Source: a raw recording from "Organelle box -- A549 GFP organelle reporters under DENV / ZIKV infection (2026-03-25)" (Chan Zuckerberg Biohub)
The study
Live A549 human lung adenocarcinoma cells, each well carrying one GFP-tagged organelle marker (NPM1, H2BC21, ACTB, SLC3A2 or G3BP1), were imaged in 3D every 6 h on a spinning-disk confocal, with dengue virus, with Zika virus, or uninfected (two replicate wells).

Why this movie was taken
It is one of 9 Zika fields with this marker, all from well D4; fields of one well may overlap and are not independent replicates. The collection follows organelle markers over time in infected and control wells; this field was not picked for an event. Left: GFP-SLC3A2 (plasma membrane), a maximum projection that may not span the full cell depth, shown with gamma 0.7 and fixed contrast; the brightest parts can saturate. Right: label-free phase, one plane. 0.353 µm per pixel. Four frames, at 0, 6, 12 and 18 h after the first; filming began a few hours after virus was added, exact delay and dose not given. No channel reports which cells are infected. Cells can move, divide or detach unseen between frames. No correction for bleaching, drift or focus was added.

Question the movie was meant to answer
Do the plasma-membrane marker, cell shape or cell number change over 18 h in a Zika-exposed well, and how does this compare with uninfected and dengue wells?

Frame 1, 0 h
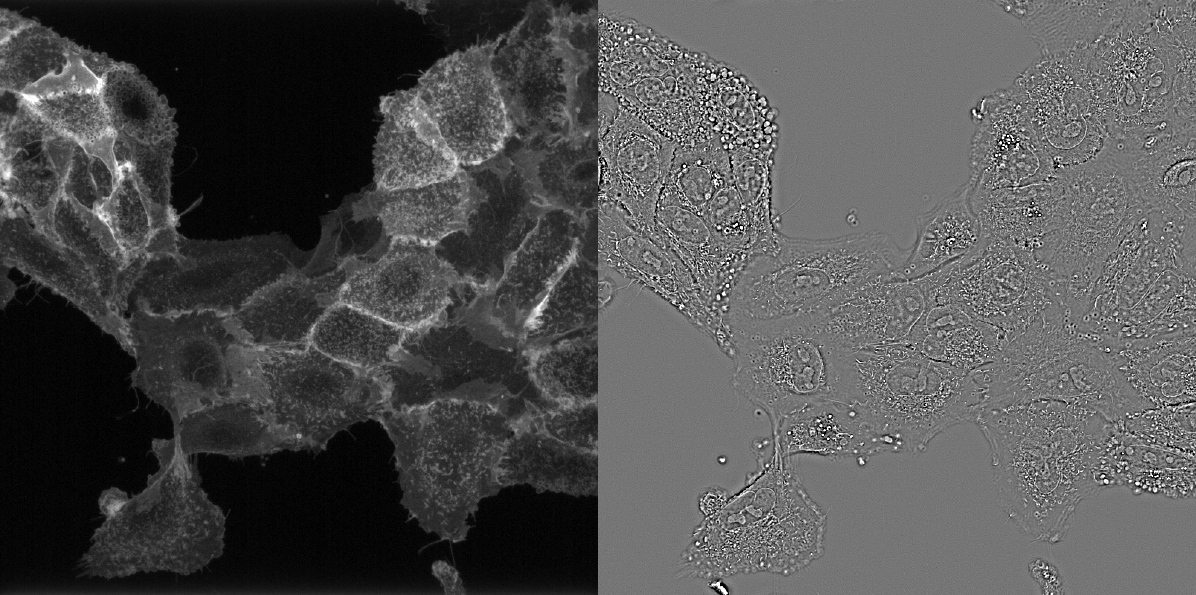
These A549 cells, an epithelial line from a human lung adenocarcinoma, form a living, well-spread sheet with no widespread rounding or detachment. SLC3A2 (CD98 heavy chain) is a single-pass surface glycoprotein. In other work it brings amino-acid transporters such as LAT1 to the plasma membrane and interacts with integrins, linking nutrient uptake to adhesion (PMC10562705). Here GFP-SLC3A2 outlines the cells, strongest at many cell–cell borders, where the projection stacks two upright or overlapping membranes; one long border on the right is already especially bright. Short specks over the cell bodies are probably microvilli and small folds. Neighbours differ widely in signal, probably reflecting both tag expression and cell height.

The sheet is subconfluent, covering about 60% of the field: a crowded island joins a broader one through flat cells. Free edges carry fine protrusions or retraction fibres, and one spread cell stays tied to the sheet by a drawn-out, fibrous bridge, suggesting migration under tension. A flat, weakly labelled cell beside the bridge is packed with refractile granules, perhaps vacuoles or lipid droplets. The cell at the island's outer margin is studded with round bodies, and SLC3A2 rings each one, so they are probably plasma-membrane blebs, where membrane bulges from the cortex under pressure. Neither feature identifies infection.

Zika enters by endocytosis and replicates on remodelled ER, so early infection need not alter the surface. The series tests whether SLC3A2, cell shape or cell number changes later; with infected cells unmarked, only comparison with control wells can assign a cause.

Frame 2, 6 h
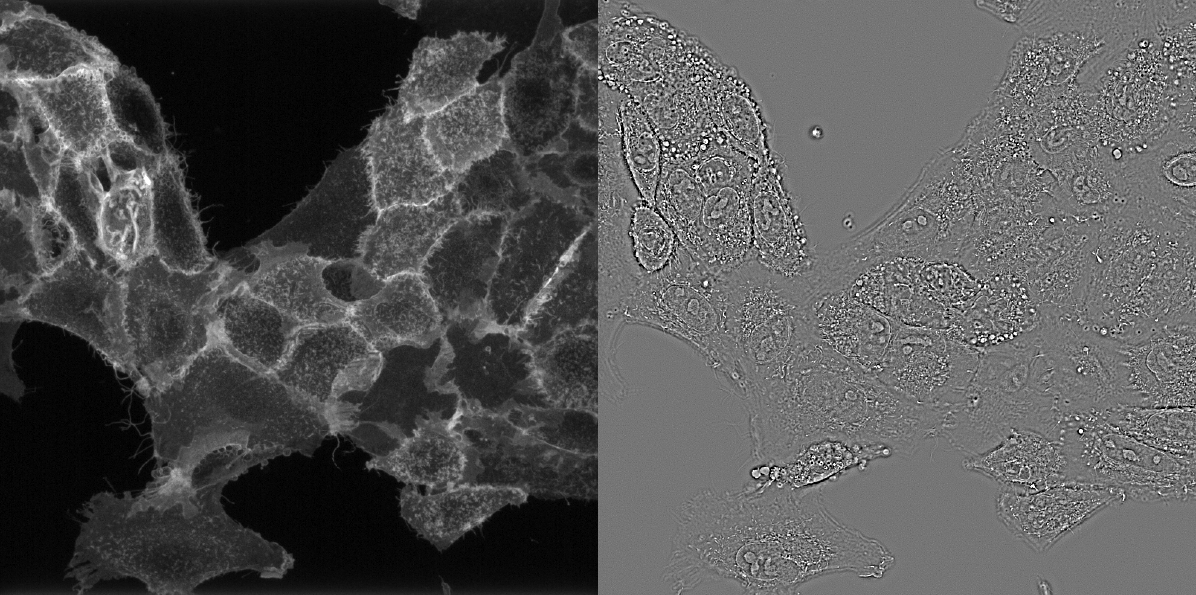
The sheet has remodelled by migration and changing contacts while keeping SLC3A2 at the surface. Borders and microvillus-like specks remain clear, with no general marker loss, rounding or detachment. A thin, weakly labelled cell now spreads along the notch between the crowded island and the broader sheet, and another broad cell occupies the lower edge, so cells cover about 68% of the field. Branched fibres trailing from that region are probably retraction fibres, membrane tethers left on the substrate as an edge withdraws. The formerly tethered cell has flattened and lengthened, its drawn-out bridge now replaced by a short contact, so tension there has probably eased. The blebbed cell at the island's margin has lost most of its blebs, its cortex apparently settling.

One compact cell in the island carries thick, winding SLC3A2-rich ridges. Its outline is no narrower than before and phase still shows a nucleus with nucleoli beneath them, so the ridges are folded surface membrane on an apparently intact cell; what raised them is unclear. The granule-packed cell that lay flat beside the bridge has probably drawn in, for a narrow, granule-packed cell with a blebbed margin now lies there, contracting or stressed. Two smaller cells lie near where one spread cell stood at the lower right; division is possible but unseen. None of this requires infection.

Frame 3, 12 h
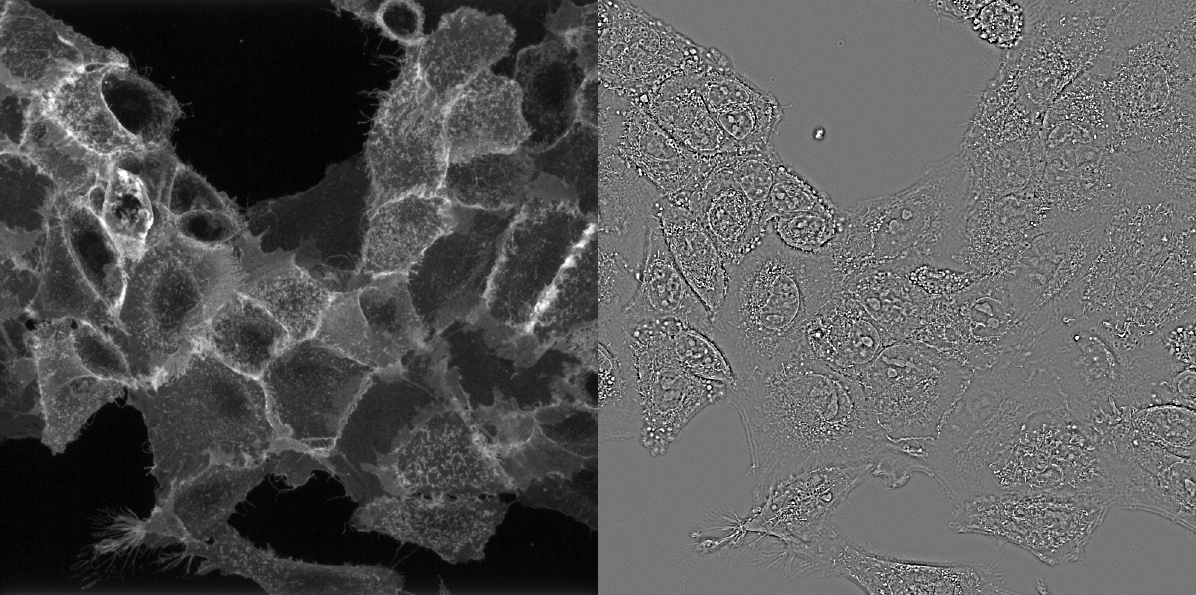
The sheet is still closing its gaps by spreading, and it keeps SLC3A2 at the surface. In the notch, cells have advanced the floor by roughly 16 µm, making it shallower, and cells now occupy much of the formerly open ground beside the broad sheet cell; about three quarters of the field is covered. The lower-right pair persists and has flattened.

The formerly tethered cell has probably moved on, for a long cell now lies to one side of its old position. The ground it has vacated carries a large fan of fibres and a second, smaller comb, all within its 6 h outline. These are probably its retraction fibres, left attached where its edge withdrew. The fan converges on the end of a spread, granule-rich cell, which may also have helped form it. That cell lies where the narrow, blebbed cell lay; if it is the same cell, the earlier contraction was reversible, not fatal.

In the island, the compact cell stays bright, but its winding ridges have become knobbly patches around a dark centre, and phase now shows a granular disc without clear nucleoli, so it may be deteriorating. The marginal cell has lost its blebs, and two nuclei lie within its outline with no SLC3A2 border between them; a recent division, a binucleate cell or overlap would fit. At the island's tip, two small nucleated cells abut where one elongated cell stood; division or rearrangement would fit. The long border on the right has thickened and brightened, probably from overlapping or folded membranes.

A rounded cell with a knobbly, granule-packed rim at the upper edge, ringed by SLC3A2, could be mitotic or detaching. One such cell shows no Zika effect.

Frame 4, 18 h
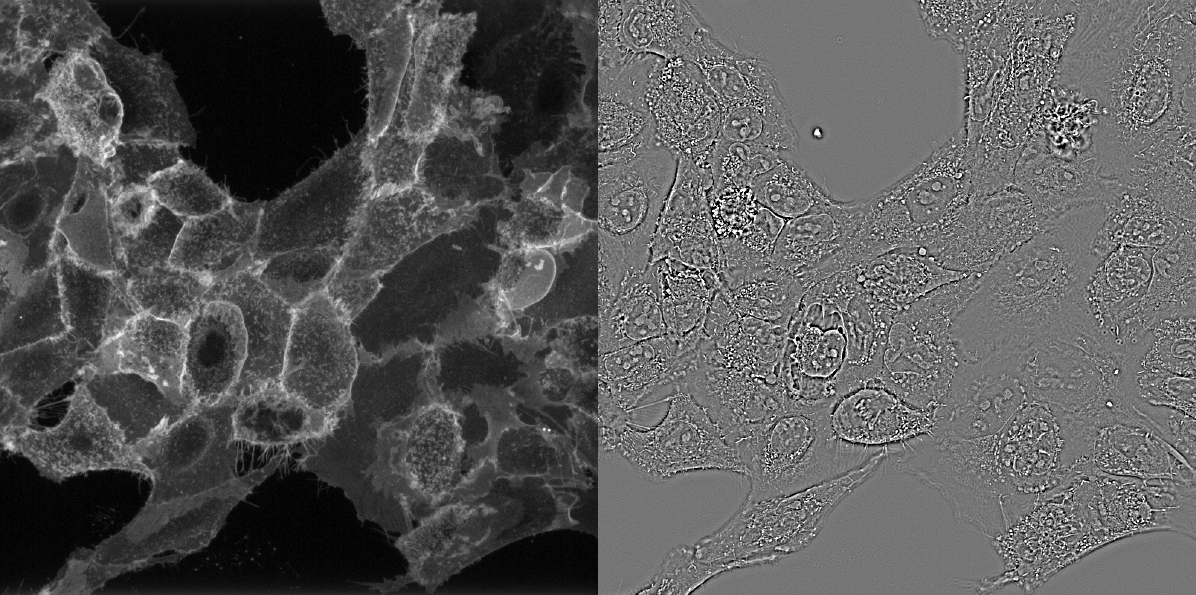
The sheet stays intact and mostly flat, now covering about 80% of the field, while single cells round up or probably die within it. SLC3A2 still marks borders and microvillus-like specks, so trafficking to the surface shows no general failure. In the notch, cells now share straighter, well-marked borders along a smooth free edge.

At the lower margin, an oval cell with a smooth, sharp outline stands above a comb of retraction fibres. In phase it holds short, dense rods at its centre and no visible nuclear envelope or nucleoli, so it is probably in mitosis, the rods being condensed chromosomes. In other work, cells entering mitosis take apart their focal adhesions, round up and stay moored by such fibres (PMC9106588).

Two compact clumps of coarse, dense granules have appeared. The one in the island, with a folded SLC3A2 ring, sits within a few micrometres of the compact cell of 12 h, among neighbours that barely moved, so that cell has probably shrunk and died. The other, on the right, is a tangle of folded, weakly labelled membrane, probably a dying or shed cell; its origin is unclear.

The probable fan-bearing cell is now a long spindle without its fan. The straight border on the right, bright since the first frame and thickest at 12 h, has been dismantled as the contact rearranged. In its place lies a smooth SLC3A2 dome about 20 µm long beside a normal-looking nucleus, either a large bleb or a sheet of membrane overlapping a neighbour.

Zika could contribute to the deaths, but crowding and ordinary turnover fit equally well, and this field alone cannot distinguish them.

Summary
A549 cells hold together as an adhesive sheet while individual cells migrate, spread, round up and occasionally die. SLC3A2 sits on their surface, where, from other work, it supports amino-acid transport and integrin adhesion. At 0 h its tagged form outlined borders, short surface projections and the blebs of one marginal cell, and one spread cell was tied to the sheet by a drawn-out bridge. By 6 h that bridge had been replaced by a short contact, cells were spreading into the notch between island and sheet, and one crowded cell carried thick membrane folds. By 12 h the notch floor had advanced, the tethered cell had probably moved on, leaving a fan of retraction fibres on the ground it had held, and the folded cell had turned granular. At 18 h the sheet was still continuous; one oval cell moored by fibres was probably in mitosis, the folded cell had probably become a dense clump, and a second clump suggested another dying or shed cell. The sheet thus kept spreading without losing its surface marker, with limited late damage at most.

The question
In this field SLC3A2 stays at the surface in all four frames, with no general loss or relocation. Its mean level over covered ground, corrected for the display gamma, rises by about a tenth; saturation is negligible, but projection, cell height and uncorrected bleaching limit any claim about amount. Cell shape changes only locally. Covered area grows from about 61% to 80% of the field, closing nearly half of the open ground. Cell number was not reliably countable, because cells cross the field edges and flat or overlapping nuclei are hard to see, but nothing shows widespread cell loss.

The control fields examined behave alike. Three fields from the two uninfected wells closed about a third to a half of their open ground, and one dengue field and another Zika field about two thirds and four fifths. Marker level changed by roughly −4% to +32% in uninfected fields, about −2% in dengue and +24% in the second Zika field, so this field lies within the uninfected range. Probable mitotic cells moored by fibres also occur in uninfected wells. Coarse granular clumps at 18 h appear in both Zika fields and the dengue field but not in the three uninfected ones. The uninfected fields were sparser and the numbers are tiny, so crowding could explain this as well as virus. Infected cells are unmarked, and in other A549 work a Zika cycle takes about a day (PMC9431523), so 18 h of filming may end before most damage. No Zika effect on the marker, shape or spreading is evident here, and a modest one is not excluded.

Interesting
1. SLC3A2-bearing specks lie on bare substrate at 18 h, where the fibre fan and the long migrating cell had been at 12 h; about 70% of the specks counted near the lower margin lie on ground covered then, though only a fifth of that open ground was. Migrating cells leave retraction fibres that can break or swell into migrasomes (PMC9786993); debris from dying cells could look similar. Confidence is moderate that this is cell membrane, low for migrasomes. Imaging every few minutes with a tetraspanin-4 marker would test it.

2. One central cell at 18 h has a sharp oval SLC3A2 outline, with curved folds and clear spaces around a nucleus that still has nucleoli, so it is not in mid-mitosis. It could be vacuolated, rounding on top of neighbours, or enclosed by another cell. Zika causes vacuolation in some other cells (PMC6971992), but confidence in that here is low. The full z-stack plus viral-antigen and LAMP1 staining would separate these.

3. The island's compact cell passes from winding membrane ridges over an intact nucleus (6 h), to knobbly patches over a granular disc (12 h), to a dense clump (18 h). Surface refolding may come before death by many hours, or the ridges may belong to a second cell lying on top. Confidence that it is one cell is moderate. Imaging every 15 minutes with a caspase or membrane-integrity dye would test it.

